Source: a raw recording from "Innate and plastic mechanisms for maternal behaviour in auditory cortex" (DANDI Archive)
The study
The authors imaged calcium in excitatory or inhibitory neurons of the auditory cortex of female mice while playing pure tones, recorded pup distress calls, or calls morphed to be faster or slower. They ask how much of the cortex's sensitivity to pup calls is innate, and how experience with pups and oxytocin shape it.

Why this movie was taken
It is one of many recordings made to compare sound responses between animals with different pup experience; it was not chosen for what it shows and may be uneventful. Filmed in vivo is the left auditory cortex of a C57BL/6 virgin female co-housed with a mother and litter. Two-photon imaging of a calcium indicator (type not recorded) in excitatory neurons; a cell brightens as calcium rises with firing. Pure tones were played, but sound times and frequencies are not given. One grey panel, scale not recorded. The clip runs 0 to 59.14 s (232 frames, about 0.26 s apart), cut from raw frames 50-283 of 900, so 0 s is not the recording's start. A 3-frame running mean (0.8 s) and slight smoothing blur fast events; contrast is fixed. Motion and bleaching are not corrected, so image shifts or focus changes can mimic brightness changes.

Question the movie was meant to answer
Which excitatory neurons, if any, change in calcium signal while pure tones are played, when, and by how much?

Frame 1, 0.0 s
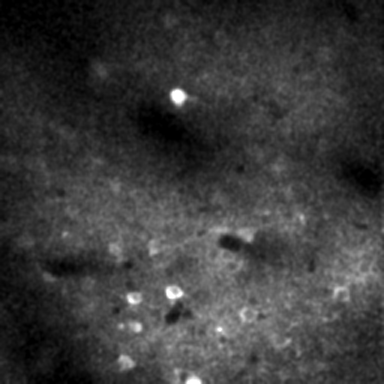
Excitatory neurons of the auditory cortex are seen here in the living brain, among a haze of dendrites and axons (neuropil) that also carries the calcium indicator. When thalamic and local synapses drive such a neuron to spike, voltage-gated channels admit calcium. Pumps and exchangers clear it over a few hundred milliseconds, but indicators typically stretch the signal to about a second. In other auditory cortex work, pure tones drive a sparse, frequency-tuned subset of cells, so most neurons may stay quiet to any one tone. The recording tests which cells these are in a female living with pups.

Several somata in the lower half form rings because the indicator fills the cytoplasm but is largely excluded from the nucleus; the two brightest rings lie just above a dark gap, probably a blood vessel. Other dark patches are probably vessels or their shadows, which also dim cells beneath them. The isolated, solid bright soma in the upper half lacks a dark nucleus. It may be strongly loaded, with indicator in its nucleus as sometimes happens in overexpressing or unhealthy cells, or cut off-centre, or saturated on this display.

One frame cannot separate firing from high expression, so these brightnesses are only baselines. Activity would show as a rise and decay in one soma while its neighbours hold steady.

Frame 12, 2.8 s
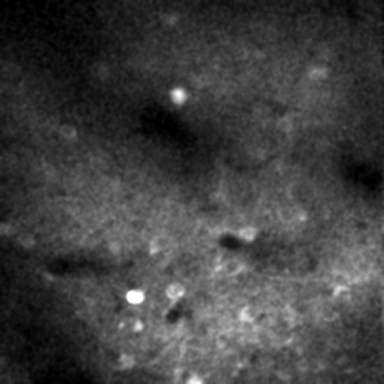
One excitatory neuron probably fires a burst here: the left of the two bright rings fades until about 1.5 s, recovers slightly by 2.3 s, then surges to a solid, display-saturating soma by 2.8 s. Its close neighbours do not surge with it, so calcium entry during spiking explains this better than movement. The hidden nucleus may only reflect saturation. A tone could have driven it, but spontaneous firing fits equally well.

The right ring fades over the first 1.5 s, as expected when a cell clears calcium after earlier firing, so its starting brightness was probably not a baseline, as I had called it. It then recovers a little and thickens by 2.6–2.8 s, alongside the burst but far more weakly.

Neuropil across the field also brightens by about a tenth at 2.6–2.8 s, probably from shared activity in axons and dendrites, while the tissue hardly slides. The upper solid soma declines smoothly throughout, which suits slow calcium clearance. However, faint new rings appear elsewhere, so a small focal shift may add to these weaker changes.

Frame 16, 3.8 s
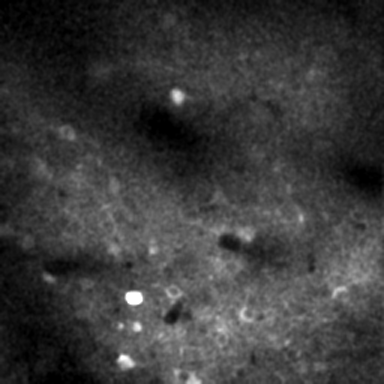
The bursting neuron keeps its calcium high, its soma still solid and display-saturating throughout this second. Continued spiking or slow indicator unbinding could hold it there, and saturation would hide the start of any decay.

The ring-shaped neuron to its right changes between 3.1 and 3.3 s from a broad, mottled disc to a small, thin ring with a dark nucleus, while neuropil across the field and the upper-right soma dim too. Shared activity that peaked near 2.8 s may be ending, with calcium cleared from somata and neuropil together. However, the ring's outline narrows, another soma to its right sharpens into a cup, and fine neurites come into view. Calcium alone explains those less well, so a small depth shift probably contributes.

A soma below the bursting cell brightens steadily from 2.8 to 3.8 s. It is probably firing, because the tissue barely slides and the paired spots between the two cells hold steady. The cell edging the dark band to the left changes too little to tell. The upper solid soma goes on fading smoothly, as slow calcium clearance would predict.

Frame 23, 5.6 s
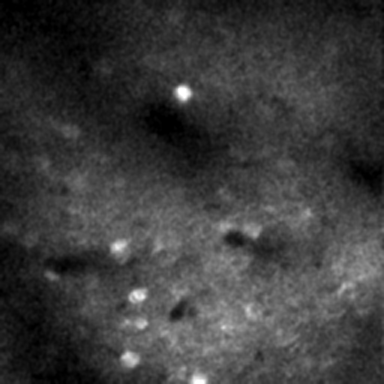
A second excitatory neuron probably fires here. The soma at the inner end of the left dark band is faint until 4.4 s, rises by 4.6–4.9 s while the tissue is still steady, becomes one of the brightest cells by 5.1 s and is dimming by 5.6 s. That fast rise and slower fall suits a burst followed by calcium clearance. The brain starts to slide only from about 5.1 s, blurring the small rings and fine neurites, so movement may distort the fall but does not explain the rise.

The earlier bursting neuron loses its saturating signal, shrinking slightly by 4.6 s and showing a dark nucleus again by 5.1–5.6 s. It is probably clearing calcium as firing stops, though defocus may contribute.

The upper soma, fading until 3.8 s, brightens by roughly 40% between 3.8 and 4.6 s while the lower rings stay sharp and in place. A new burst in that cell is therefore likelier than refocusing. The soma at the lower edge partly slides into view as the tissue shifts, so its brightening is not evidence of firing.

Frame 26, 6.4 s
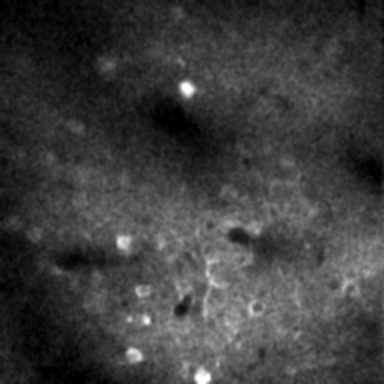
The first bursting neuron has now lost most of its calcium signal, passing from a bright soma at 5.6 s to a dimmer disc by 6.1 s and a thin ring around a dark nucleus by 6.4 s. Calcium clearance after firing is the likely cause, because the paired spots below it stay visible throughout, although the final thinning of the ring coincides with refocusing after the blur.

The brain is displaced furthest at about 6.4 s, and the plane is not the one seen at 3.8 s. The neuron above the dark gap now shows only an open cup, the soma farther right is a closed ring where it had been a cup, and a branching neurite has appeared across the centre. That neurite may have entered focus or may be carrying calcium itself.

The soma at the inner end of the left dark band is still bright and has not kept fading since 5.6 s, so continued spiking or slow indicator decay fits better than the brief burst I suggested. The paired spots sharpen along with the neurite, so their brightening probably reflects focus. The tissue's slide brings the lower-edge soma further into view.

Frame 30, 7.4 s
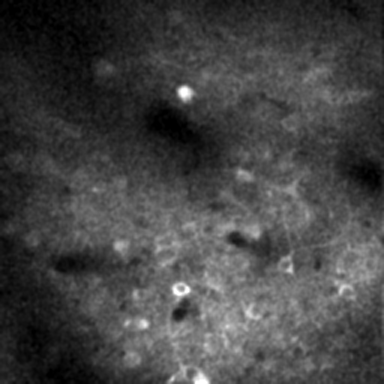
The ring-shaped neuron above the dark gap probably fires here, as the brain slides back from its greatest displacement. It is the right-hand ring of the opening frame: an open cup at 6.4–6.9 s, a faint closed ring at 7.2 s and a very bright one at 7.4 s. It is much brighter than its thin ring at 3.8 s, so calcium entry probably adds to refocusing. Its nucleus stays dark, showing indicator in the cytoplasm.

Other excitatory neurons appear with it. A small angular soma with thin processes, probably the dendrites of a pyramidal cell, emerges farther right, somata show near the top of the neuropil, and neuropil brightens broadly. Gains outweigh losses, which favours a shared rise in activity, perhaps evoked by a tone. However, the movement is real: the branching neurite fades and the closed ring farther right breaks into a cup, so some of these changes are depth shifts.

The first bursting neuron's ring and the soma by the left dark band both fade. Calcium clearance may contribute, but the shift prevents using the band cell's decay to judge how long it fired.

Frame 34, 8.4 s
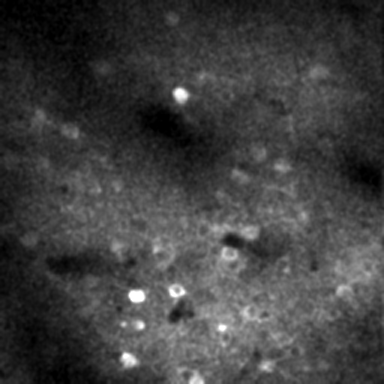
The neuron that burst at about 2.8 s, identified by the paired spots just below it, probably fires again. It is barely visible at 7.4 s, a partial ring at 7.7 s, bright by 7.9 s and a solid, display-saturating soma by 8.2–8.4 s. The paired spots change far less, so spike-driven calcium entry probably adds to any gain from refocusing. A repeat response to tones is possible, but so is spontaneous firing.

The ringed neuron above the dark gap thickens until 7.7–7.9 s, its nucleus partly filling in, then thins by 8.4 s. A short calcium transient would fit this, as would passage through focus.

The plane is still drifting: the angular soma and long neurite fade while new rings appear beneath the small vessel-like gap and other somata emerge farther away. The soma below the paired spots brightens sharply between 7.9 and 8.2 s, and a compact spot to the right of the gap grows too. Either may be active, but the drift leaves both uncertain.

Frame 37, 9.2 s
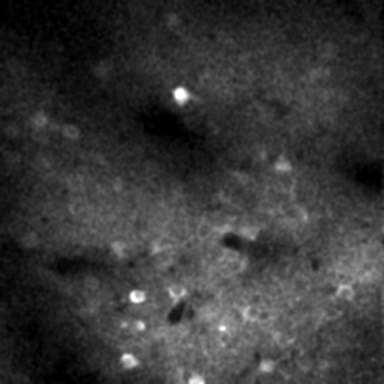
The neuron that burst twice is probably beginning to clear calcium from its second episode: its soma stays saturated through 8.7 s, then by 9.0–9.2 s shrinks slightly and its darker nucleus starts to reappear. The soma below the paired spots declines only a little, and the tissue has almost stopped sliding, so spiking and indicator decay explain this fall better than movement.

Other neurons fade over the same second. The ring beneath the small vessel-like gap, bright at 8.4 s, sinks back into the neuropil, and the neuron above the dark gap opens from a bright closed ring into a dim cup, close to the form it had before it brightened. Neuropil dims as well. Calcium clearance after shared activity would produce these falls together, though a small change of plane may alter the outlines.

The angular cell seen at 7.4 s has gone by now. The arched soma at the far right is a different neuron, which holds much the same brightness. The upper solid soma is bright again from 8.7 s, perhaps after a new burst. No other soma clearly starts firing.

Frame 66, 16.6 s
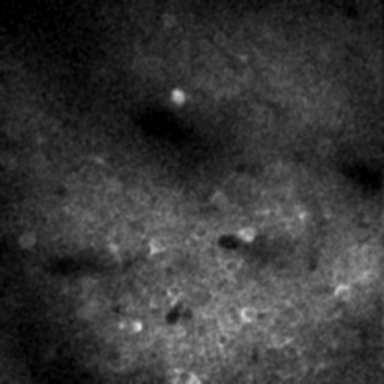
The soma below the paired spots probably fires in this interval, giving the clearest evidence of activity. It dims after 9.2 s and is nearly lost by 12.8 s, then is bright again at 14.1 s, weaker at 15.4 s and gone by 16.6 s. The paired spots stay bright throughout, so a calcium transient explains this better than refocusing, and its earlier brightening was more likely activity too. A tone may have driven it, but spontaneous firing fits equally well.

The neuron that burst twice finishes clearing calcium, falling from a bright soma to a faint ring by 10.5 s, while the far-right arched cell and the cup above the dark gap keep their outlines. It does not visibly fire again.

The upper solid soma dims below saturation without revealing a nucleus, so saturation alone did not hide it; nuclear indicator or an off-centre cut remains possible. It brightens modestly again near 15–16 s, perhaps from a few spikes, although the tissue slides briefly at about that time. Elsewhere the upper-right soma disappears, while the soma beside the small vessel-like gap stays steadily bright.

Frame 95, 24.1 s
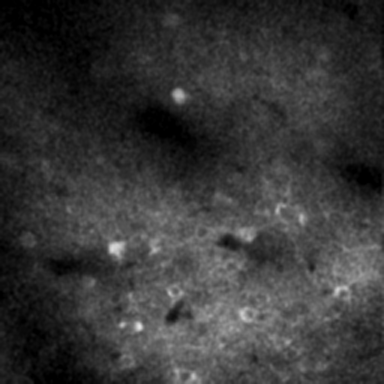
Three excitatory neurons probably fire at staggered times. The soma by the left dark band starts to rise at about 17.4 s and the upper solid soma about 0.3 s later, both reaching display saturation by 17.9–18.4 s. The soma beside the small vessel-like gap and the paired spots change little, so focus alone is an unlikely cause. A shared tone could drive both cells, but so could coincidence.

The band soma loses half its rise within about 0.5 s, but the upper soma takes about 3 s. Slow clearance from an indicator-filled nucleus could explain that tail, as could continued spiking.

The soma below the paired spots fires twice, briefly near 18.5–18.9 s and more strongly at 20.0 s, saturating by 20.5–21.5 s and nearly lost by 23.6 s.

The neuron that burst at about 2.8 and 8.2 s shows a small, brief rise near 23.6 s, perhaps a weak burst. At 24.1 s the band soma brightens again together with an angular neurite by the larger vessel shadow. The vessel outlines, paired spots and resting rings hold steady, so shared calcium entry is likelier than refocusing.

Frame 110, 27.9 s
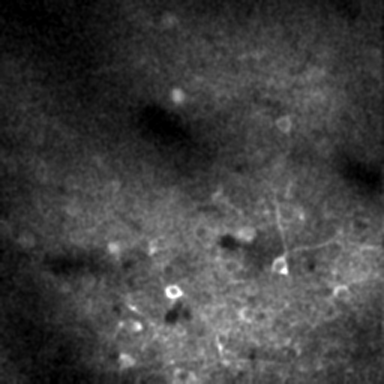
The neuron above the dark gap and an angular neuron beside the larger vessel shadow probably fire together near 27.9 s. The first is a dim cup at 27.1 s and a display-saturating ring by 27.9 s. The second is absent until about 27.6 s, then lights up with two long, thin processes, probably dendrites of a pyramidal cell into which back-propagating spikes carry calcium. An upper-right ring, several neurites and the neuropil brighten in the same half second. Almost nothing is lost in exchange: the paired spots, vessel outlines and resting rings stay where they were. A change of plane should remove some cells as it adds others, so shared spiking explains this better. A tone could have driven it, as could spontaneous population activity.

Earlier, the soma by the left dark band peaks at 24.6 s and falls by 26.1 s, while the angular neurite to its upper right fades more slowly. A short burst followed by clearance fits, as the paired spots persist.

The tissue slides briefly near 26.6 s and returns, which explains the blurred ring just before. The soma below the paired spots strengthens by 27.9 s and may have joined the shared activity.

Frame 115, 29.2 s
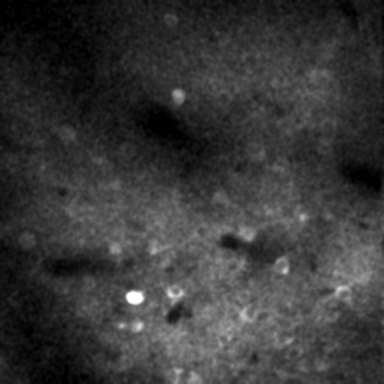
The neuron that burst at about 2.8 and 8.2 s fires strongly again. Just above the paired spots its soma is absent at 27.9 s, a pale ring at 28.2 s and solid and display-saturating by 28.4 s, where it stays through 29.2 s. The paired spots hold steady or dim slightly, and at rest this cell was only a faint ring at 10.5 s, so calcium entry during spiking explains the surge.

The angular pyramidal cell and the neuron above the dark gap meanwhile clear their calcium. The thin dendrites vanish first, as expected for processes with little volume to empty, and the somata follow, each losing half its rise within about 0.8 s of its 28.4 s peak. The unrelated neurites, upper-right ring and neuropil fade with them while resting cells keep their outlines, so this looks like the end of a shared response rather than a departing plane.

The same order, with the neuron above the gap and the pyramidal cell first and the burster about 0.4 s later, was seen at 7.4–8.4 s. These cells may form an ensemble that one stimulus recruits repeatedly. Local connections or different response latencies could set the order, and a tone remains a possible trigger.

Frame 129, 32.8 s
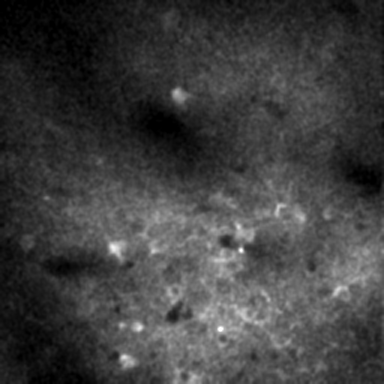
The neuron that burst at about 28.4 s now clears its calcium: its soma is still very bright at 29.7 s, a pale ring around a dark nucleus by 30.5 s and lost in the neuropil by 31.5 s. The paired spots stay bright and the neuron above the dark gap keeps its ring, so indicator decay after spiking explains this fall. The last trace of the angular pyramidal cell fades too.

The soma below the paired spots probably fires briefly as the first cell fades, appearing by 30.2–30.5 s and disappearing by 31.5 s while nearby outlines hold.

At 32.8 s a different group of cells brightens together: the soma by the left dark band, the soma below the paired spots, a soma beneath the small vessel-like gap, the angular neurite by the larger vessel shadow, two compact spots that may be dendrites cut crosswise, and a broad patch of central neuropil. Nearly every change is a gain, and the vessel, paired spots and resting rings stay in place, so shared synaptic drive is much likelier than an abrupt plane shift. The vessel-like gap looks smaller mainly because cells at its edge light up. A tone could have delivered that drive.

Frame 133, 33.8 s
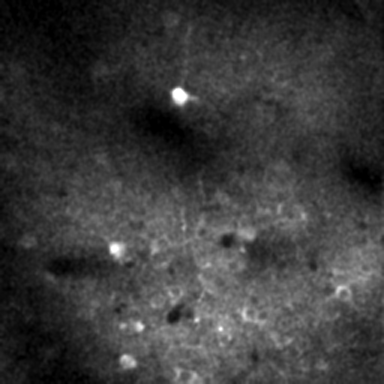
The upper solid neuron fires a new burst as part of the shared activity that began at 32.8 s. Its soma climbs from moderate brightness at 32.8 s to display saturation by 33.3 s and stays there through 33.8 s, so its peak is hidden. Its outline stays in place, as in the activity near 17.9 s, while a short process, probably a proximal dendrite, lights up on its right side. Back-propagating spikes could carry calcium into that dendrite. The faint neurite leading up from the soma may be another of its dendrites.

The band soma peaks at about 33.3 s, having begun to rise roughly 0.3 s before the upper one, then dims. The same two cells rose in the same order near 17.9 s, which makes a shared, repeatable drive, perhaps a tone, more plausible.

Central neuropil and the soma beneath the vessel-like gap dim by 33.5 s as the shared response ends. After 33.0 s thin neurites emerge across the centre and the far-right arch closes into a ring, so a small depth shift may accompany this, although the tissue hardly slides and the paired spots stay bright.

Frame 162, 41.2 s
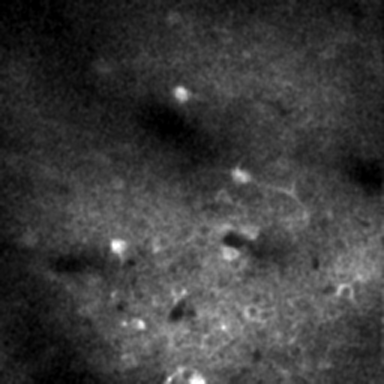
A neuron not seen active before fires here: the soma between the repeat burster and the ring above the dark gap. It is a faint disc at 35.1 s, brightest near 37 s and almost lost by 38.4 s. The paired spots and the ring hold steady, so this is a clean calcium transient. The repeat burster itself, farther left above the spots, stays silent throughout.

The upper solid neuron and the band soma both lose calcium signal after 33.8 s, the band soma quickly and the upper one slowly until 38.7 s, as after 17.9 s.

From about 39.2 s a larger group becomes active. An angular soma above the vessel-like gap lights up with a branching process, probably a dendrite; it is not the pyramidal cell of 27.9 s, which lies below and to the right and stays dark. The soma beneath the gap then surges from near background at 39.4 s to display saturation by 40.2–40.5 s and falls by 41.2 s. The band, upper and lower-edge somata and a compact spot also brighten. Gains far outnumber losses and nearby landmarks hold, so spiking explains this better than a plane shift. A shared tone is possible, but the rises are spread over more than a second.

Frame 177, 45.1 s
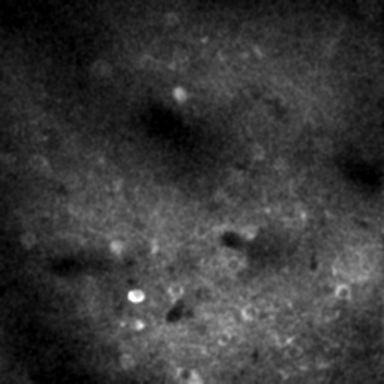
The neuron that burst at about 2.8, 8.2 and 28.4 s fires another strong burst. Its soma is invisible at 43.0 s, saturating by 43.8–44.5 s, and by 45.1 s slightly smaller with its nucleus faintly showing, as if calcium clearance has begun. The paired spots stay steady, so spiking explains the surge. Its strong bursts begin at about 2.4, 7.8, 28.2 and 43.5 s, so the gaps are close to one, four and three times 5.1 s. A sound repeated on a fixed cycle would produce that spacing, although without tone times the link is an inference. The pyramidal cell and the neuron above the dark gap brighten weakly at its onset, as in its earlier bursts.

Before this, the neuron between the burster and that ring fires its second transient, from 41.4 s to a peak at 42.0 s and back near background by 43.0 s. A thin process and a curved, branching neurite light up with it, probably carrying calcium.

The soma beneath the vessel-like gap surges again at 42.5–43.0 s and falls by 43.8 s. The band soma dips at 42.0 s and recovers with it, so shared drive is likely; the tissue moves only slightly. The upper soma's later decline is again slower.

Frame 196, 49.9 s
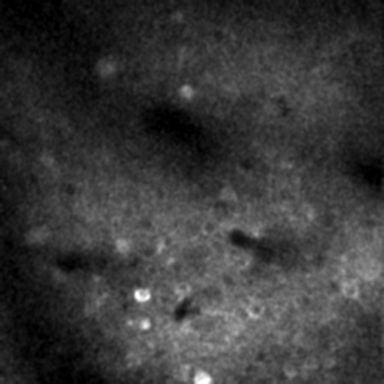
The neuron that fired at about 43.8 s clears its calcium and then fires again. Its soma falls from near saturation at 45.1 s to a pale ring by 45.8 s and almost to nothing by 46.6 s. The paired spots and the far-right cup persist, so indicator decay after spiking explains this loss. The soma is only a faint ring at 48.4 s, showing the quiet cell still in the plane, yet it is saturating by 48.9–49.2 s. By 49.9 s its nucleus is reappearing, so clearance has begun. This burst starts about 5.1 s after the last, continuing the regular timing and strengthening the case for a periodic drive, most plausibly the tones. The pyramidal cell does not join it this time, so the burster can respond without its usual companions.

The lower-edge soma, dim at 49.2 s, saturates by 49.9 s as the burster declines. The brain slides in this interval and brings slightly more of that soma into view, but its interior also brightens sharply, so calcium entry probably contributes. The soma beside the vessel-like gap nearly vanishes and the gap lengthens, so depth changes too. The two rises are staggered, which gives little support for one shared response.

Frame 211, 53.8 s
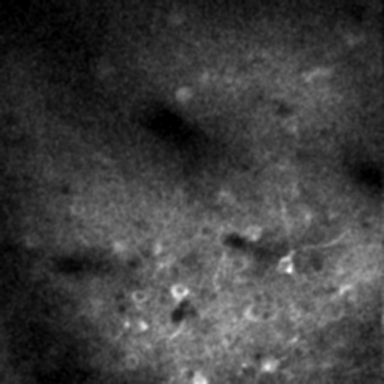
The angular pyramidal cell and the neuron above the dark gap probably fire together again near 53.8 s. Within half a second the pyramidal soma reappears with its two long, thin dendrite-like processes, and the neuron above the gap goes from a faint to a very bright ring, while a lower-right soma, an upper-right streak and the surrounding neuropil also brighten. This nearly repeats 27.9 s. The paired spots, vessel outlines and resting rings hold steady and almost every change is a gain, so shared spiking explains the repeat better than a return to one depth. The repeat burster is still only a faint ring.

Earlier, the neuron that fired near 49.2 s finishes clearing its calcium, falling to a pale ring by 50.7 s and vanishing by 51.2 s while the paired spots persist. The brain is displaced sideways around 50 s and then partly returns, so defocus may add to the final loss. An arched soma above the vessel-like gap brightens with a thin process at 50.2–50.9 s, and the soma below the paired spots at about 51.5–52.5 s; both may have fired briefly. The lower-edge soma stays bright but dims somewhat by 52.7 s, suggesting prolonged spiking or slow clearance rather than one short burst.

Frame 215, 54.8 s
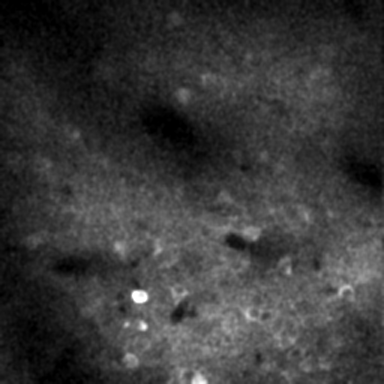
The repeat burster fires again, about 5.2 s after its previous onset. Its soma is a faint ring at 53.8 s, a bright ring with a partly filled nucleus by 54.0 s, and solid and display-saturating from 54.3 s. The quiet cell was already cut through mid-soma just beforehand and the paired spots barely change, so spike-driven calcium entry explains the surge. Its peak is hidden, and clearance has hardly begun by 54.8 s.

Its companions clear calcium meanwhile. The pyramidal cell's long dendrites vanish first and its soma fades after 54.3 s; the neuron above the dark gap thins to a dim cup, its resting form; the lower-right soma and upper-right streak disappear. The tissue hardly slides, so decay after a shared response fits better than a moving plane.

This order, pyramidal cell and ring first and the burster about 0.4 s later, was also seen near 7.4–8.4 and 27.9–29.2 s. It points to a recurring ensemble, and its regular timing favours a repeated tone over spontaneous movement or arousal, although neither sound nor behaviour is recorded. The soma below the paired spots brightens modestly, which may be weak activity.

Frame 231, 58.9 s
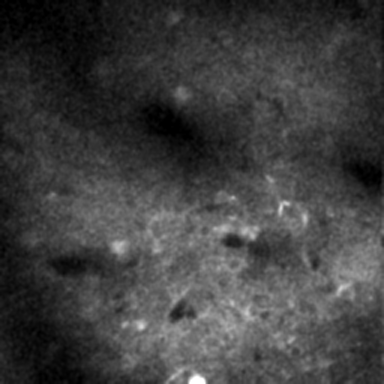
The repeat burster clears calcium from its latest burst: its solid soma opens into a bright ring around a dark nucleus by 55.6 s, falls to a faint ring by 56.1 s and is lost by 56.8 s. The paired spots and far-right arch persist, so indicator decay after spiking explains this better than defocus, and its pace matches earlier bursts.

The soma below the paired spots probably fires briefly next. Weak at 56.3–56.8 s, it is a bright ring at 57.3–57.6 s, weaker at 58.1 s and nearly gone by 58.9 s; its rise and initial fall occur while the spots hold steady. The lower-edge soma stays bright with some fluctuation, extending its activity to about 9 s, perhaps through several bursts that saturation blurs together.

By 58.9 s another group brightens: the angular neurites near the larger vessel shadow, central neuropil and the soma by the left dark band, the same cells that rose together at 32.8 s. Gains outnumber losses and the tissue barely slides, so renewed shared activity is likely, although the cup above the dark gap loses its shape and a small depth change may add to it. It comes about 5.1 s after the response at 53.8 s, as a regular tone sequence would produce.

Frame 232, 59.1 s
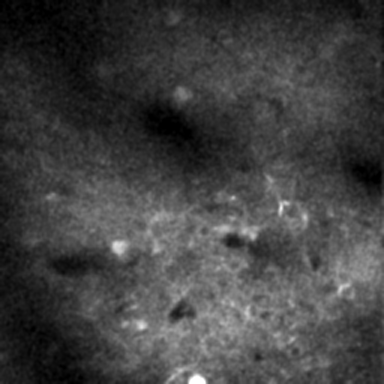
The soma by the left dark band gains a little more calcium signal as the clip ends, becoming brighter and more compact while the paired spots, the angular neurites and the ring they partly enclose barely change. That steadiness over this single step favours calcium entry over refocusing, and the cell seems to be joining the shared rise that began just before. Its peak lies beyond the recording.

The repeat burster shows no new burst yet. A faint streak appears near its place above the paired spots, possibly part of its rim, but the change is too small to call activity. If it follows the 5.1 s spacing it would be due at about this moment, so the clip ends too early to show whether it skips this turn, as it has skipped others. The lower-edge soma stays saturated, so continued spiking and slow clearance still cannot be separated.

Across the minute, a sparse set of excitatory neurons fires, some alone and some in recurring groups, the repeat burster giving the most convincing and most regular series of calcium transients. Saturation hides their size, and without tone times their cause stays an inference.

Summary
In auditory cortex, thalamic and local synapses drive excitatory neurons to spike. Calcium then enters the soma and is pumped out, so each burst appears as a rise and slower fall. Here a sparse set of neurons fires amid indicator-filled neuropil. The repeat burster above the paired spots fires six strong bursts, starting near 2.4, 7.8, 28.2, 43.5, 48.7 and 53.9 s, with a weak one near 23.3 s. The burst starts fit a 5.13 s cycle to within about 0.13 s, and several cycles pass without one. The neuron above the dark gap and the angular pyramidal cell light up just before it near 7.3, 27.8 and 53.5 s. Another group, with the band soma, angular neurites and central neuropil, rises near 32.8 and 58.9 s, joined at 33.0 s by the upper solid soma. Other cells fire at other times: the soma below the spots often, the neuron between burster and ring near 37.0 and 42.0 s, and the soma beneath the vessel-like gap near 40.5 and 42.8 s. The lower-edge soma stays bright from 49.9 s to the end. The brain slides most at 5–8 and 47–52 s, where focus is least certain.

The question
The movie answers this partly. The repeat burster changes most convincingly, from near background to display saturation within about 0.8 s while the paired spots hold steady, losing half its rise about 1.3–1.5 s after most peaks. The frame at 45.1 s shows it just past one peak, and the one at 59.1 s shows it quiet. The ring, pyramidal cell, upper soma, band soma, soma below the spots, neuron between burster and ring, and soma beneath the gap also show clear transients; the lower-edge soma is less certain. "How much" stays open: the strongest signals saturate, which hides their peaks. Without tone times no change can be assigned to a sound, but the burster's fixed cycle is what regularly spaced tones would give. A rhythm near 5.1 s also appears in field-wide brightness in two of three other pure-tone recordings checked, and in neither of two pup-call recordings.

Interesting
1. The burster's onsets fall on multiples of 5.13 s. A tone sequence at that spacing, with only some tones effective for this cell, is the simplest explanation; an internal rhythm is another. Confidence in the spacing is fairly high, in tones as its cause moderate. Motion-corrected traces from all 900 frames, aligned to tone times and compared with silence, would test it.

2. Two groups of cells recur separately: the ring, pyramidal cell and burster, and the band soma, angular neurites and central neuropil. Different tone frequencies may recruit differently tuned ensembles, or local connections may bind them. Confidence is moderate that the groups are real, because gains far outnumber losses when they appear, and low on the cause. Their frequency tuning, with a static second fluorophore to exclude depth changes, would test it.

3. The upper solid soma takes about 3 s to lose half its rise after 17.9 and 33.5 s, whereas the band soma takes 0.5–1 s. Indicator in its nucleus, strong calcium buffering or continued spiking could explain this. Confidence is fairly high that the decays differ, low on the cause. Cell-attached recording with imaging, followed by histology for nuclear indicator, would separate these.

